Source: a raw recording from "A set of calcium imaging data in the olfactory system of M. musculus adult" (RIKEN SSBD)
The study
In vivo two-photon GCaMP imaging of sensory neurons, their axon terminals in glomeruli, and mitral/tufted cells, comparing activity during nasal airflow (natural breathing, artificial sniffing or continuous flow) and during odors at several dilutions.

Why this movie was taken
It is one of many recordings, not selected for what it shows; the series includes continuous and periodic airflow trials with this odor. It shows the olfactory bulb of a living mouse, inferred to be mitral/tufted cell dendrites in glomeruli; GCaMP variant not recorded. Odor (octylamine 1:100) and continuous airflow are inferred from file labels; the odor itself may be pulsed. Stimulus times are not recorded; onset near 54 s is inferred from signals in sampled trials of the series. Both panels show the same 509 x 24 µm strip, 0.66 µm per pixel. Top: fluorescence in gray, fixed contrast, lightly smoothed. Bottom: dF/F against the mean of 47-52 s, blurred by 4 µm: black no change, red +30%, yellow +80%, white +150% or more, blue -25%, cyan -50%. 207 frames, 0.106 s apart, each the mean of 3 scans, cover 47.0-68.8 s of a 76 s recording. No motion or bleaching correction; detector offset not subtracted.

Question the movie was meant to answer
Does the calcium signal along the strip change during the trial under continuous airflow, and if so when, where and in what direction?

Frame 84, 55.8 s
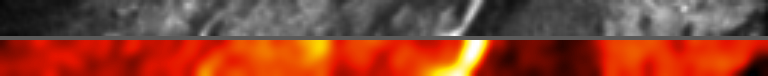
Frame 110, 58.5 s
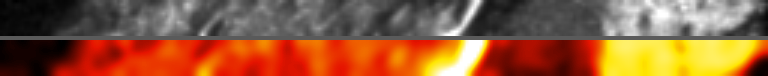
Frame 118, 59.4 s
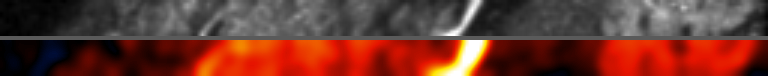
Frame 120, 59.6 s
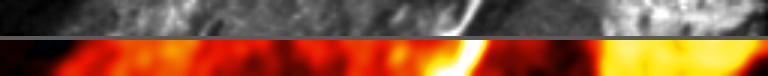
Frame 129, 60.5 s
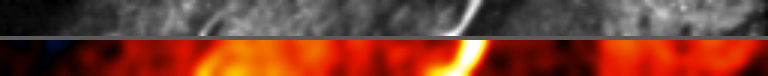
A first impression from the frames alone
One process joins about a second late, then holds a very high, hardly pulsing calcium signal that outlasts the odor by seconds. Seen: at 55.0 s, when almost the whole strip is excited, the fibre's position is among the few places still near baseline. It brightens from about 55.3 s, passes 150% by 55.7 s, shows no clear 0.6 s pulses while its neighbours pulse, and fades only by about 67.5 s, keeping its place. Display clipping at 150% could hide pulses in its core. Inference: delayed switch-on and persistence resemble a plateau or sustained firing state, or a compartment with slow calcium clearance, rather than the rapidly tracking tuft response. The process could belong to a cell of a glomerulus outside the strip.

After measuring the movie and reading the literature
One nerve fibre stays active after the smell
In a mouse's olfactory bulb, one thin nerve fibre switched on about a second after its neighbours when an odor arrived, barely pulsed while they pulsed strongly, and kept a raised calcium signal for about three to five seconds after the neighbours' odor response had ended, in all three trials examined.

When octylamine reaches this strip of olfactory bulb, most of it responds within a fraction of a second and then pulses every 0.6 s. One thin process in the dark gap beside a group of tufts behaves differently, as the first reader said. This holds in 3 of 3 trials, but they are repeats of one fibre in one field, and no blank or other odor could be opened.

Measured on the gray panel rather than the clipped colours, the fibre half-rises at 55.6 s, against 54.6 s for the far tufts. None of 89, 89 and 65 responsive blocks elsewhere in the three trials rises as late. It reaches about eight times its resting brightness. Tufts swing by about a quarter of their mean, the fibre by 2-3%: a weak but real ripple, 0.17-0.20 s behind them. The tufts collapse at 60.65 s and sink below baseline; the fibre keeps three quarters of its plateau at 61.5 s and returns to rest by 67.5 s. The other trials give half falls about 4-5 s after the tufts. Averaging three scans per frame and light smoothing could soften pulses, but would soften the tufts' pulses too, and cannot make a seconds-long tail. A single optical plane cannot show whose process this is. The excerpt ends at 68.8 s.

Why it persists is untested. My first argument against slow clearance was partly wrong: the decline accelerates, but an exponential seen through a saturating indicator does that too, and fits far better than a plain exponential, with a similar rate in all three trials. It still misses structure above the noise. Two facts favour continuing drive. The fibre's largest small event before odor clears in about 0.3 s. And in the one periodic-airflow trial the tail is a train of pulses, 13-14% in amplitude and about 0.24 s behind the tuft, present without background subtraction. Calcium is being renewed there. In the two continuous trials no rhythm appears in the tail, so renewal is inferred. Compression probably also hides part of the rhythm on the plateau, so a flat top is not proof of steady firing. Residual octylamine, network drive and an intrinsic plateau all remain open.

The source paper was not readable. The nearest paper opened reports slowly rising, tonic and outlasting glutamate signals at mitral/tufted dendrites, and persistent mitral discharge is named in a 2009 title I could not open. This is a clear case of a known kind; the phase-shifted, airflow-paced tail is the less familiar part and rests on one trial.

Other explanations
1. Slow clearance of a large calcium load seen through a saturating indicator: about 20% as the main cause of the continuous-trial tails. For: saturated-decay fit, similar rate in 3 of 3 trials. Against: residual structure above noise, repeated rises in the Oca_20 tail, fast pre-odor decay; a large load could clear more slowly than a small one.
2. Residual octylamine in mucus or tubing as the source of the continuing drive: about 40% as a contributor; it is a cause of sustained firing, not an alternative to it. For: a low-volatility amine (general knowledge), tail pulses follow periodic airflow. Against: neighbours fall below baseline, though that may be glomerulus-specific. Not excluded.
3. Intrinsic plateau or bistable state: about 15%. For: late, near-uniform, steep rise. Against: graded decline, graded pre-odor events, rhythm-following tail. Undecided without voltage or a concentration series.
4. Indicator compression flattening plateau pulses: about 60% as a partial contributor. Plateau ripple is 2-3%; the same fibre at a lower level in the Oca_20 tail shows 13-14%. So the flat top cannot be read as steady firing.
5. Motion, focus, spill-over, display clipping: below 3%.
6. Cell of a glomerulus outside the strip: not testable. The lower end curls under a tuft that has a different phase in the Oca_20 tail.

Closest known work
NEAREST OPENED: PMC8059884 (passages). Glutamate onto mitral/tufted dendrites includes slow 'facilitating' rises, prolonged increases returning slowly to baseline after odor offset, and many tonic signals without breathing pulses; calcium in the same glomeruli matched these patterns. Same: slow start, weak pulsing, outlasting. Differs: whole glomeruli; here one process among pulsing neighbours, with a pulsing tail in the one periodic trial.
PMC13066794 (opened in passages): mouse mitral/tufted glomerular calcium with odor-specific activity long after 5 s odors; ON and OFF ensembles nearly exclusive. Differs: this fibre is ON and persists.
PMC3578271 (opened in passages): juxtaglomerular OFF cells; they start at offset, this one does not.
PMC7378796, PMC10957668 (opened in passages): mitral and tufted cells lock to different sniff phases; not about after-odor activity.
PMC3610170 (opened in passages): sniff-locked glomerular M/T signals; no such fibre in passages read.
NOT OPENED: Matsumoto et al. 2009, J Neurophysiol 101:1890, 'Odor-induced persistent discharge of mitral cells in the mouse olfactory bulb' (title only), by title the same phenomenon. Patterson et al. 2013, PMC3761593 (not in the open collection).
LEFT AS NEW: only the single-process view and its phase-shifted, airflow-paced tail (1 trial).

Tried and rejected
Rejected as explanations: drift, repeated frames, gray saturation, bleed-through. Propagation along the fibre: shaft times differ by less than a frame; the hook is mixed with neuropil and not used. Early inhibition before the rise: the both-flank subtraction dips only because the left flank brightens; not claimed. 0.6 s rhythm in the continuous tails: none (p 0.62 and 0.32), while the same fit finds the tufts during odor (far tufts R2 0.95-0.96 in main and Oca_17) and the Oca_20 tail. Withdrawn after re-check: accelerating decline and selected fastest falls as evidence against clearance. The nearer fibre around x=200 also stays raised but is mixed with neuropil and does not return by 68.8 s. A few pixels at the far-left lower edge also show a strong tail but were not analysed.

